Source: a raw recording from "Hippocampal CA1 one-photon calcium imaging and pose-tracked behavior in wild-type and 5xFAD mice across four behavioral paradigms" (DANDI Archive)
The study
The collection was made for asking how hippocampal CA1 cells represent place, movement, objects and context across days, genotypes (wild-type, 5xFAD) and treatments (saline, MK-801), in open fields and a contextual fear task.

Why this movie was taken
It is a routine recording, not chosen for its content. A wild-type male mouse (H31, 8 months) freely explores a 44 x 44 cm arena with four fixed objects, day 1 of 4. Dorsal CA1 is imaged through a GRIN lens; GCaMP6s (AAV, CAG promoter) brightens as calcium rises. Left: fluorescence. Right: local rise above each pixel's 30th percentile, diffuse background removed, black 0 to white +52.1%; field-wide changes show only on the left. The clip runs 59.52 s from 275 s into the session, 169 frames, about 0.35 s apart, each averaging 7 raw frames, so fast events are blurred. Pixels 2.53 µm; motion-corrected; lossy compression leaves blocky texture; no bleaching correction. The animal is not shown. Scored behaviour: mean speed up to 11 cm/s at 4-8 s and 24-26 s, 0-2 cm/s from 32 s; at object 4 10.9-13.3 s; rearing 11.8-12.4 and 19.5-21.2 s; in the centre 24.4-27.4 and 28.7-32.1 s, then briefly around 41-43 and 53-54 s; otherwise mostly by the wall. No treatment is stated.

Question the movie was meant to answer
Which spots in CA1 change brightness, where and when, and does this relate to the mouse's movement, position or object contact?

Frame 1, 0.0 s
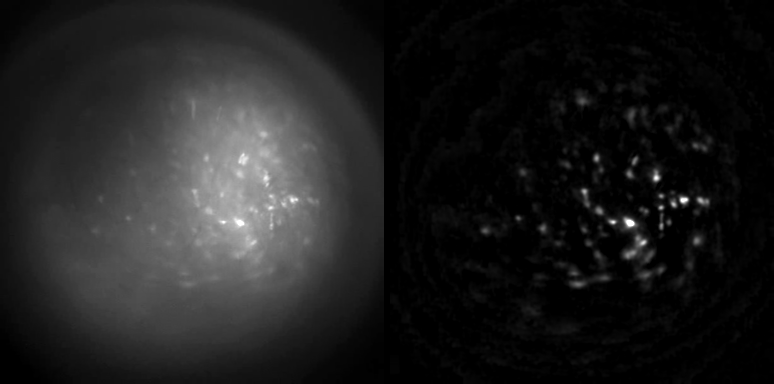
These are mostly pyramidal neurons, probably, in the dorsal CA1 of a freely exploring mouse, though the CAG promoter does not restrict GCaMP6s to them. CA1 neurons integrate input from CA3 and entorhinal cortex. In other recordings, many pyramidal cells fire in bursts when the animal crosses a particular place, while inhibition keeps most of the others quiet. Spikes open voltage-gated calcium channels, and the sensor reports the calcium entry with a decay of a second or more, so brightness now also carries firing from the preceding moments. The recording asks whether such cells switch on with running, rearing, object contact or position.

At the start, dozens of compact, soma-sized sources already stand above their own low baselines. The strongest lie in a loose cluster and neighbouring chain within the bright, expressing part of the field, with dimmer ones around them. This suggests that a sparse subset is active or recently was, but one frame cannot separate transients from the slower decline of bleaching. The diffuse glow probably mixes out-of-focus cells and neuropil. Stretched spots near the rim may be somata distorted by the lens rather than dendrites, and the beaded line is of uncertain identity. The mouse is scored as leaving a corner for the wall and is already moving, at about 8 cm/s on average over the first two seconds.

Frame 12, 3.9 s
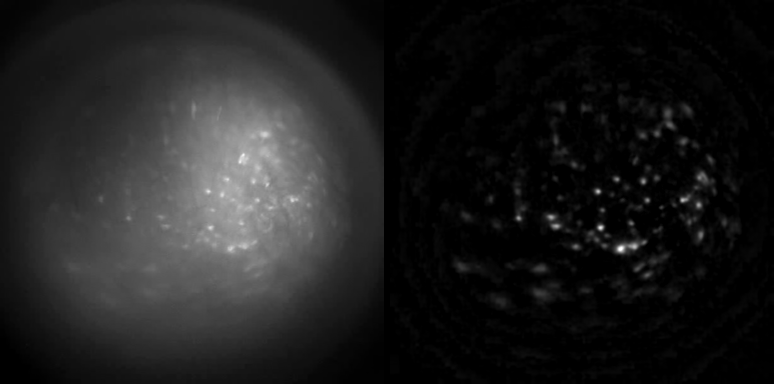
The active set turns over within four seconds, as expected if different CA1 neurons fire brief bursts in turn while calcium from earlier bursts is cleared. The strongest starting cell dims steadily and is faint by 3.9 s, while its neighbouring cluster and the beaded line also fade. Meanwhile a short row of central cells lights up around 1.4 s. One of them peaks near 2.1 s and then declines, and a cell close by joins at about 2.5 s. By 3.9 s a compact group at the margin of the bright region has risen sharply within about a second, with weaker, blurred sources in the dimmer tissue beyond.

Falls and rises this fast, in different cells, show that the strongest initial signals were mainly transients, not bleaching. The sequence could reflect place fields crossed along the wall, but without the mouse's path this is a guess. The mouse is already moving at about 6-8 cm/s throughout, so the turnover does not wait for its faster run. The last group rises from about 3.2 s, just before that run, a single coincidence that cannot separate speed from position.

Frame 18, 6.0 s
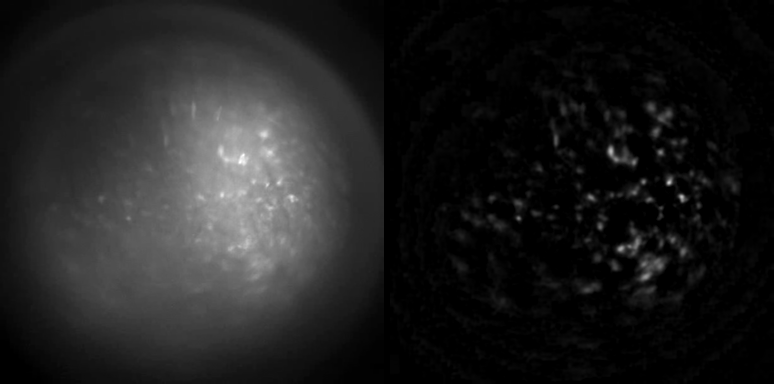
Activity passes to new CA1 cells as the mouse runs through a corner (scored 4.4-5.5 s) and on along the wall. The marginal group dims from about 4.3 s but stays visible at 6.0 s, consistent with slow calcium clearance and sensor decay. Toward the rim, one cell switches on at 4.6 s, right beside a cell that was bright at the start, and a neighbour follows at 5.0 s. Both are still visible at 6.0 s, while a central cell also rises by 5.0 s and then weakens. This staggered recruitment would fit place fields entered in turn, but speed-linked firing fits too.

Many fading sources lose about a fifth of their signal together between 4.3 and 4.6 s, roughly twice the usual loss per frame, and several then look smeared. Tissue shifting in depth during the run may therefore contribute, so abrupt shared changes are weaker evidence of calcium clearance than the staggered ones.

By 6.0 s, a curved source appears within one frame in the upper part of the bright region, also in the raw fluorescence. Its larger, irregular outline suggests several adjoining cells or a cell with processes. Its abrupt local onset favours calcium entry, without excluding movement.

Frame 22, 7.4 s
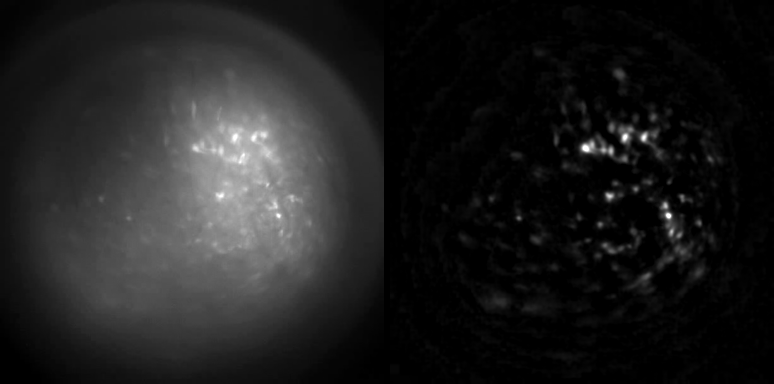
Late in the scored fast run, a new set of CA1 cells takes over as the earlier set fades. The curved source holds until 6.4 s. Separate soma-sized spots then join one end of it at 6.7 s, and the outermost becomes the strongest by 7.4 s while the original arc dims. This supports the earlier suggestion of several adjoining cells, probably firing at staggered times, though a cell with processes is not excluded.

Two nearby cells rise from 6.7 to 7.4 s, a central cell switches on at 6.7 s and stays bright, and across the field one cell appears at 7.1 s, followed by a short row beside it. Meanwhile the marginal group and many sources in the dimmer tissue weaken.

Place-field firing along the run could produce this order, but in other studies CA1 place fields show little anatomical ordering, so the clustering may instead reflect shared input or overlapping out-of-focus light. Such local, staggered rises argue for calcium transients, although a depth shift could contribute to the widespread fading.

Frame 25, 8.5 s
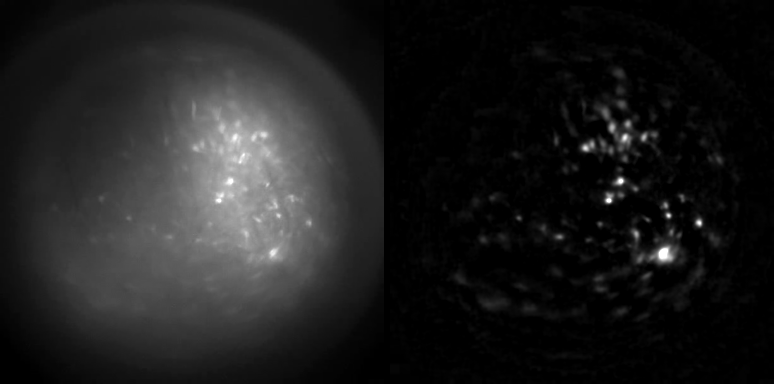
As the scored fast run ends, activity shifts to a few strongly active CA1 cells. A rimward cell switches on by 7.8 s and stays bright. Near the lower margin of the bright region, a diffuse glow at 7.8 s becomes the strongest source by 8.1 s and is still bright at 8.5 s, also in raw fluorescence. This fast rise and hold fits a burst of spikes admitting calcium faster than it is cleared. Its halo is probably scattered light, though active neighbours or processes could contribute.

In the centre, a spot joins an already active one at 7.8 s, and another cell strengthens from 8.1 to 8.5 s. Meanwhile the former arc, the row across from it and the strongest upper cell fade.

New cells joining as the run ends argues against running speed alone driving the turnover. A place, or slowing itself, could recruit them. Stretched sources in the upper cluster also strengthen, but tissue shift with changing movement could explain those.

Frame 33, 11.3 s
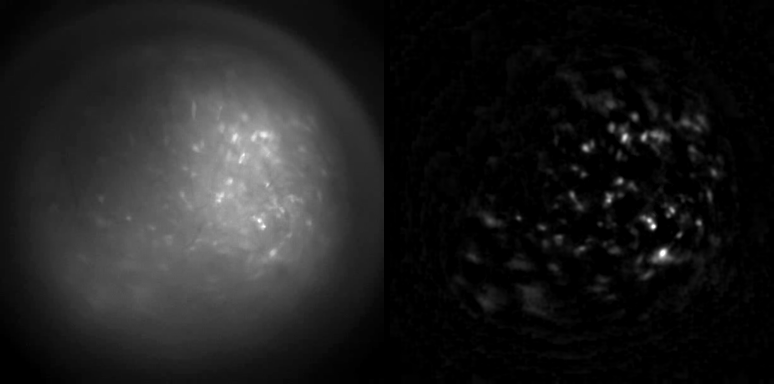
Calcium is being cleared from the CA1 cells that fired as the run ended, while a few others take over around the arrival at object 4. The strongest cell, near the lower margin, keeps brightening slightly to about 9.2 s and then dims, its halo shrinking with it. This supports scattered light from that cell as the main source of the halo. It has lost nearly half its rise by 11.3 s, a pace that fits slow sensor decay, perhaps with some continued firing.

A cell joins the central pair at 8.9 s, and another to one side switches on by 9.6 s, peaks near 9.9 s and is weak by 11.0 s: a brief burst before the scored contact.

At 11.3 s a tight group lights up within one frame along a faint curved set of sources, also in raw fluorescence. It follows contact onset (10.9 s) and precedes the scored rear, so object, place or posture could recruit it. Upper sources dip together to about 9.9 s and recover together at 10.3-10.6 s, and hazy patches spread in the dimmer tissue from 11.0 s, so tissue shift may contribute.

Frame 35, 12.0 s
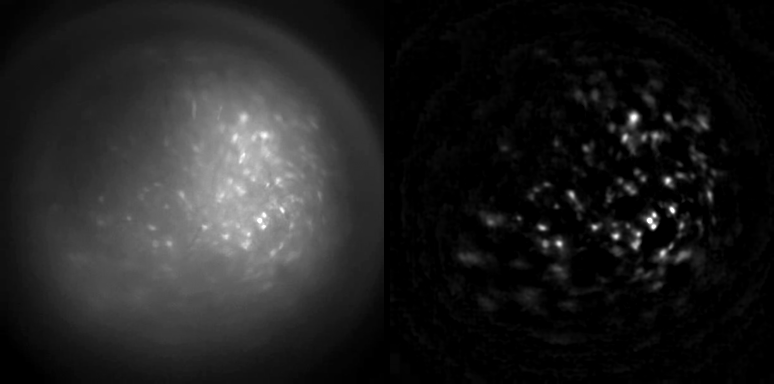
Many CA1 cells become active almost together while the mouse is at object 4 and begins its scored rear, a broader recruitment than the one-by-one turnover during the run. The tight group that lit up at 11.3 s strengthens by 11.7 s and resolves into three adjoining soma-sized spots, supporting separate neighbouring cells. A few cells in the dimmer tissue and others beside the group also rise by 11.7 s. By 12.0 s a row has joined between them, and a faint upper cell has jumped in brightness within one frame, also in raw fluorescence. The lower-margin cell keeps dimming as its calcium is cleared.

Recruitment starts around or just before rear onset (11.8 s), so object, place or preparation to rear could drive it. However, many sources also look sharper together in raw fluorescence, so head movement may have shifted the focus. The upper cell's large, local jump is better evidence of calcium entry than the widespread sharpening.

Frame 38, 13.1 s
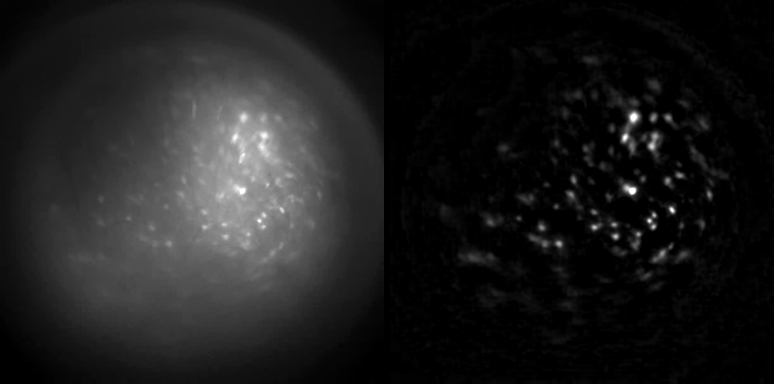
CA1 activity narrows somewhat as the rear ends, its strongest signals passing from the object-contact group to one central cell and a few upper cells. The central cell, weak at 12.0 s, is bright by 12.4 s and still gaining slightly at 13.1 s, also in raw fluorescence. This suggests spikes admitting calcium faster than it is cleared. The upper cell that jumped at 12.0 s stays bright, supporting calcium entry over a momentary focus shift. A neighbour below it strengthens by 12.4 s, and an elongated cluster beside them by 12.8 s, perhaps several overlapping cells.

The three adjoining cells fade gradually but stay sharp and separate, so falling calcium explains them better than defocus. Their decline while the mouse is still scored at object 4 argues against steady firing throughout contact; arrival, approach or posture remain possible triggers. The central cell rises near the rear's end (12.4 s), so coming down or a change of position could recruit it, but one coincidence cannot tell. Hazy sources in the dimmer tissue also weaken, where tissue shift may contribute.

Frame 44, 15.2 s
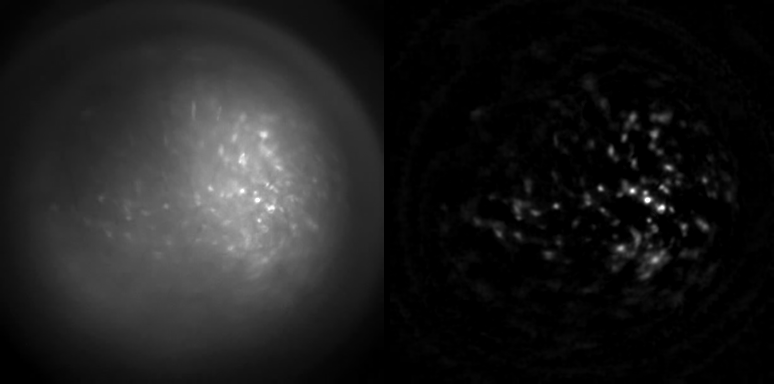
Calcium falls in the CA1 cells active around the object visit, and a new row of neighbouring cells takes over after the mouse leaves object 4 (13.3 s). The upper cell stays strong to 13.5 s, then dims over the next second. The central cell holds until about 14.2 s and declines more slowly, consistent with sensor decay after its burst, perhaps with some continued firing. The three adjoining cells keep fading.

Beside the central cell, a faint neighbour appears by 14.2 s and strengthens stepwise, while a second switches on within one frame at 15.2 s. Both now exceed the central cell, also in raw fluorescence, and nearby cells that have not moved argue against sideways drift. Leaving the object or entering a new place could recruit them, but neither is established.

Around 13.8-14.9 s many sources blur and stretch, then several central ones sharpen at 15.2 s, so tissue shift probably contributes to the upper cells' fading and to the hazy patch growing near the lower margin.

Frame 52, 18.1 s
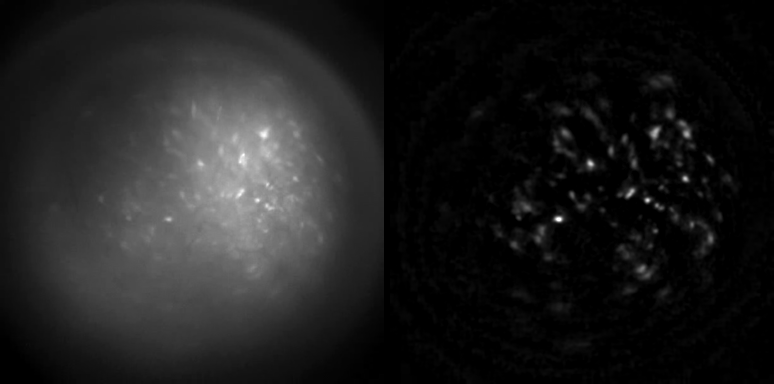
Calcium clears from the central row, and activity passes first to sources beside it and then to two cells farther out, while the mouse is between object 4 and its next scored rear. The row's middle cell brightens slightly by 15.6 s, holds through about 17.0 s and then fades. Its outer neighbour declines sooner, so the cells' bursts probably ended at different times. At the row's other end, a round source gives way to a stronger elongated one by 17.0 s, perhaps an adjoining cell or process becoming active, and a rimward cell rises by 16.7 s.

At 17.7 s two compact cells appear, one in the dimmer tissue and one at the edge of the bright region. Both strengthen by 18.1 s, also in raw fluorescence. Their focal rise amid hazy neighbours favours calcium entry over a general focus shift. They precede the rear (19.5 s) by more than a second, so position or movement along the wall is possible but unproven. Broad patches and a curved band growing from 16.7 s may instead reflect tissue shift.

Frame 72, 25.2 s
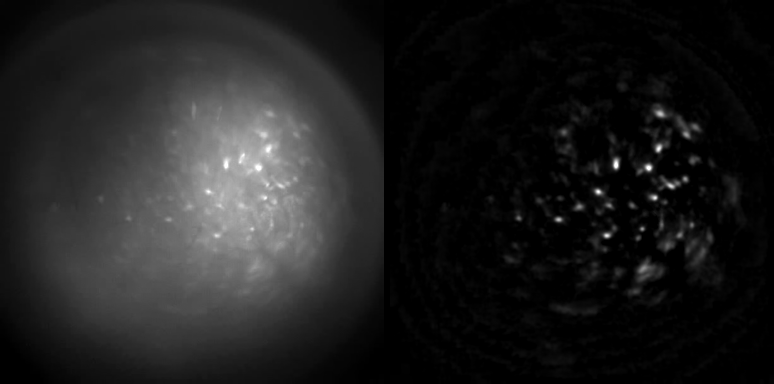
CA1 activity is sparse during the second rear, then new cells join in two abrupt steps, one after the rear ends and one as the mouse runs into the centre. The two compact cells dim from about 18.8 s as calcium is cleared, but the one in the dimmer tissue stays above half its peak until about 21 s. During the rear (19.5-21.2 s) a small central cell shows a brief rise, and a rimward cell jumps at 20.5 s and becomes the strongest by 20.9 s. The broad recruitment seen around the first rear does not recur, so object, place or focus may explain it better than rearing itself.

At 22.7 s several separated cells switch on almost together: neighbours of the rimward cell, a lower pair and an upper central cell, which stays strong to about 24.8 s. The mouse is by the wall at about 3 cm/s, so neither rearing nor fast running is needed for shared onsets. At 25.2 s several scattered cells take over in the centre, also in raw fluorescence; speed, location or both could recruit them. The cell in the dimmer tissue brightens again from 24.1 s, so cells can rejoin the active set. Smeared patches near the lower rim probably reflect tissue shift during running.

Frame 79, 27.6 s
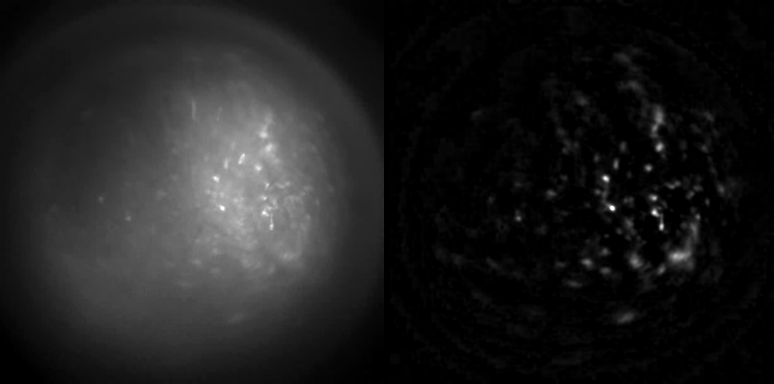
Calcium falls in the cells active at centre entry, and CA1 activity passes first to a cell pair and then to another pair as the mouse crosses the centre and leaves it. At 25.5 s one central cell brightens sharply, and below it a compact spot with a thin stalk appears within one frame. Both stay strong to about 26.2 s and then dim gradually, consistent with a short burst followed by sensor decay. The stalked source lies where the lower part of the beaded line glowed at the start, with a matching outline. The same structure lighting up again favours one cell with a process, such as a soma with a proximal dendrite, though adjoining cells in line remain possible.

Toward the dimmer tissue, one cell jumps at 27.3 s and a neighbour strengthens through 27.6 s as the first begins to fade, also in raw fluorescence. They rise around the scored exit (27.4 s), as the mouse slows from its fast run, so position or slowing is possible but unproven.

Small sources near the first pair appear together at 25.9 s and blur by 26.9 s, and hazy patches re-form at the upper and lower margins at 27.3 s; tissue shift probably contributes to both.

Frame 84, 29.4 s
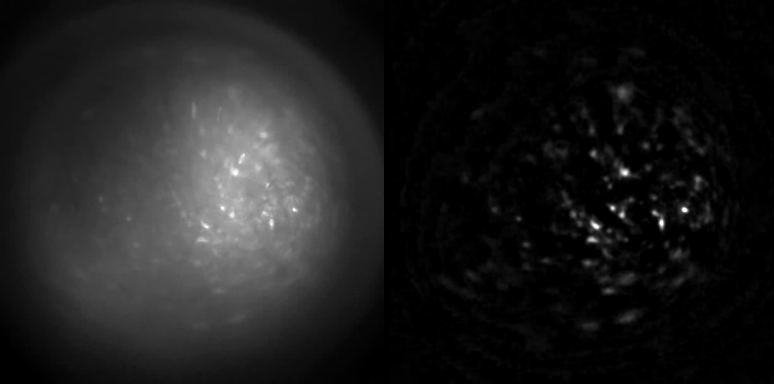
CA1 activity passes to a new, dispersed group of cells as the mouse re-enters the centre (28.7 s). The earlier pair toward the dimmer tissue fades unevenly: its upper cell is weak by 28.3 s, while its lower one dims slowly and is still visible at 29.4 s, probably because its burst was stronger or longer. A source near the lower margin rises by 28.0 s, holds to 28.3 s and then weakens before the newcomers appear.

Two sources beside the fading pair switch on at 29.1 s, and by 29.4 s a central cell and a rimward cell jump from faint to bright, also in raw fluorescence. Their onset follows centre entry, so position could recruit them, but these are not obviously the cells active at the previous entry. A compact spot also switches on along the stalked source at 29.4 s, about 10 µm from its bright end and without the stalk. It is probably a neighbouring cell overlapping the line, not a second burst of the stalked source.

Hazy patches fade and streaks form around 28.7-29.1 s, so tissue shift may contribute.

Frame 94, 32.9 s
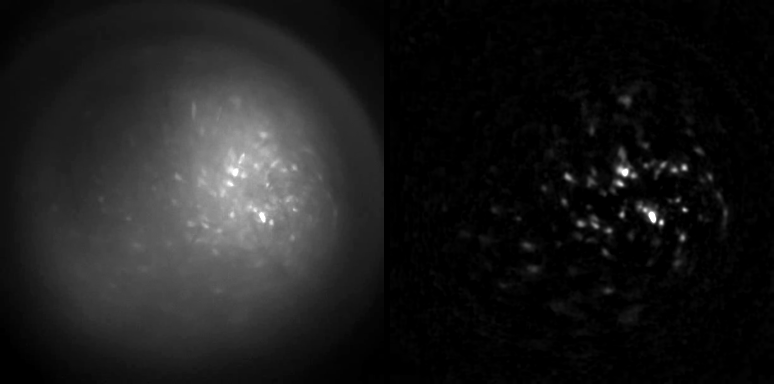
The CA1 cells recruited at centre entry fall quiet unevenly, and a smaller, stronger group takes over as the mouse slows and leaves the centre (32.1 s). The rimward cell dims gradually while the mouse is still in the centre, so continued firing throughout the visit seems unlikely. The central cell is weak by 31.2 s, then brightens again from 31.9 s and is strong at 32.9 s, a probable second burst on top of earlier clearance.

Beside an already active cell, a large source begins to rise at about 30.8 s, is the strongest by 31.9 s and stays bright, also in raw fluorescence. It rises before the scored exit and near-immobility, so stopping itself cannot be the trigger; slowing or position could be. Its elongated shape, with two peaks about 16 µm apart, may be two adjoining cells. It overlaps the three cells active at object 4 but is centred between them, so it is probably different. A cell below the central one and a row toward the rim join by 32.2-32.9 s. In other recordings, rest brings synchronous ripple-linked firing, but these blurred frames cannot test that. Hazy patches and upper streaks fade, probably partly because tissue settles.

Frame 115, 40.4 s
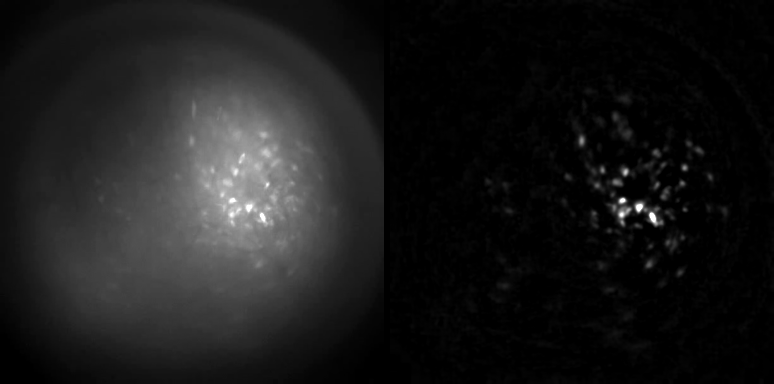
CA1 shows its broadest recruitment so far just after the mouse stops outside the centre, then narrows to a few cells that stay active for seconds instead of being replaced. From 33.3 s many cells switch on within about a second, slightly more than at object 4. They include an isolated upper cell, the central cell and its lower neighbour with a wide glow above them, and new spots below, also in raw fluorescence. This near-synchronous rise could include ripple-linked firing, but the frames are too slow to show it. By 35.4 s a ring of small sources sharpens, where a focus shift as the head settles may contribute. It occurs without an object or a rear, so neither is needed for broad recruitment.

The isolated cell then fades, and the central pair weakens by 39.0 s, consistent with calcium clearance. Meanwhile a cell beside the large source switches on by 34.4 s. Both dim or shrink to 37.9 s, brighten again by 39.0 s and remain strong at 40.4 s with the cluster next to them. Such recovery suggests renewed bursts rather than slow sensor decay alone. With speed low throughout, running cannot explain it; a fixed location or resting-state input could, and place-specific CA1 firing is known to persist during immobility [PMC11888600].

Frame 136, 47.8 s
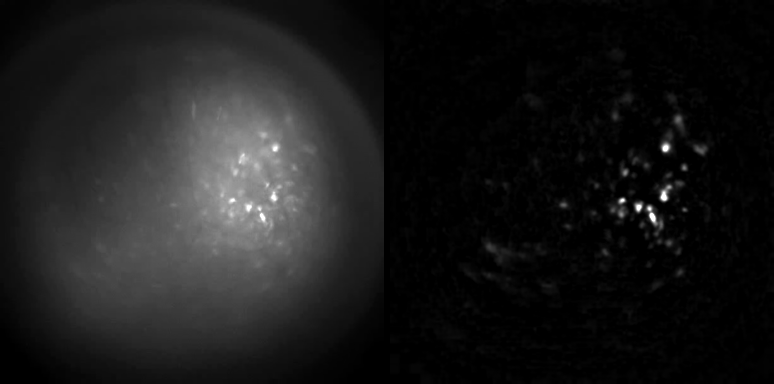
A few CA1 cells stay active for seconds while new cells join them in the part of the bright region toward the rim. The large elongated source and the cell beside it remain strong from 40.4 to 47.8 s. That is too long for sensor decay after one burst, so calcium entry probably continues, while another cell in the cluster slowly dims. The former central cell stays weak apart from a brief rise at 44.6 s.

An upper cell begins to brighten at 41.5 s and jumps to become one of the brightest at 42.5 s, also in raw fluorescence. A compact pair nearer the centre, also active around 36 s, switches on again at 43.2 s. The upper cell's first rise falls in a brief scored centre visit (41.2-41.9 s), but its jump comes while the mouse is scored by the wall between two such visits. A preferred spot near the centre's edge, or resting-state input, could drive it.

Both newcomers then dim gradually, and within two frames of each other (46.4-46.8 s) they jump back, again with the mouse by the wall. The cell beside the elongated source stays steady meanwhile, so second bursts explain this better than a focus shift. Hazy patches return in the dimmer tissue, where tissue shift may contribute.

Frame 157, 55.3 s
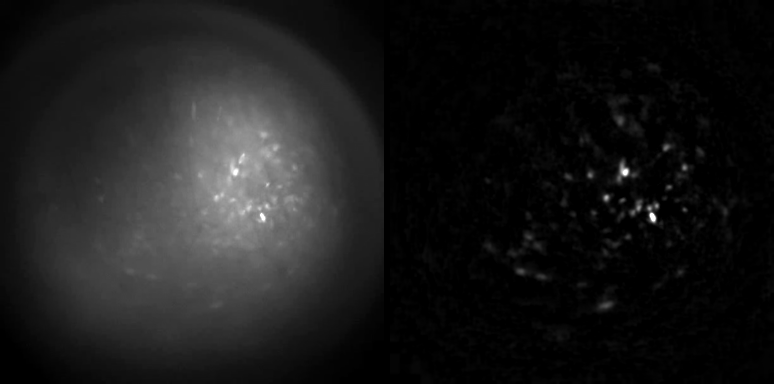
Most CA1 cells that had stayed active while the mouse was nearly still now fall quiet, but only after one more shared onset. The cell beside the elongated source holds to about 52.8 s and then loses a third or more of its signal by 53.9 s. At 50.7 s several cells around it switch on within one frame, including one at the site that led the central row after the object visit; most fade over two to three seconds. The upper cell fades to 50.3 s, brightens again at 51.4 s, then declines through the scored centre visit (about 53-54 s), which weakens the idea that the centre itself drives it.

The elongated source is still strong at 55.3 s, more than 20 s after it rose. Repeated or sustained firing fits, perhaps because the mouse stays near one place, though an unusually calcium-loaded cell is not excluded.

The central cell of 29-38 s rises modestly at 50-51 s, fades behind a faint arc, then jumps to full brightness at 54.6 s, also in raw fluorescence. Its onset just after the centre visit ends suggests a new burst in a cell used before. Many sources smear at 53.9 s, so refocusing may add to its sharpening and to the widespread fading.

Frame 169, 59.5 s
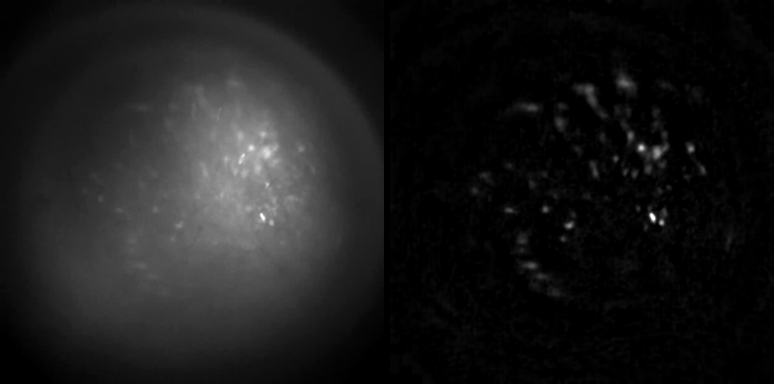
CA1 activity changes hands once more while the mouse is scored as nearly still, so running is not required for turnover. The central cell that re-fired at 54.6 s is still bright at 56.7 s, dims by 57.4 s and is weak by 58.1 s, consistent with calcium clearance after a burst. A rimward cell rises from 56.3 s to about 57.0 s and fades over the next second or two. Cells touching the elongated source brighten between 56.0 and 57.4 s, then weaken unevenly. The elongated source itself remains strong though smaller at 59.5 s, over 27 s after it rose, suggesting repeated firing at a stable location or state.

By 57.7 s a compact upper cell becomes bright and stays so, also in raw fluorescence, and a small pair near the dimmer tissue joins by 58.8 s. Long streaks and hazy patches appear with the upper cell, so a focus shift, perhaps from a head or posture change, probably explains part of this switch. Calcium entry is likelier for the rimward cell, which rose earlier. Place, posture and resting-state input remain unseparated without the mouse's path and repeated visits.

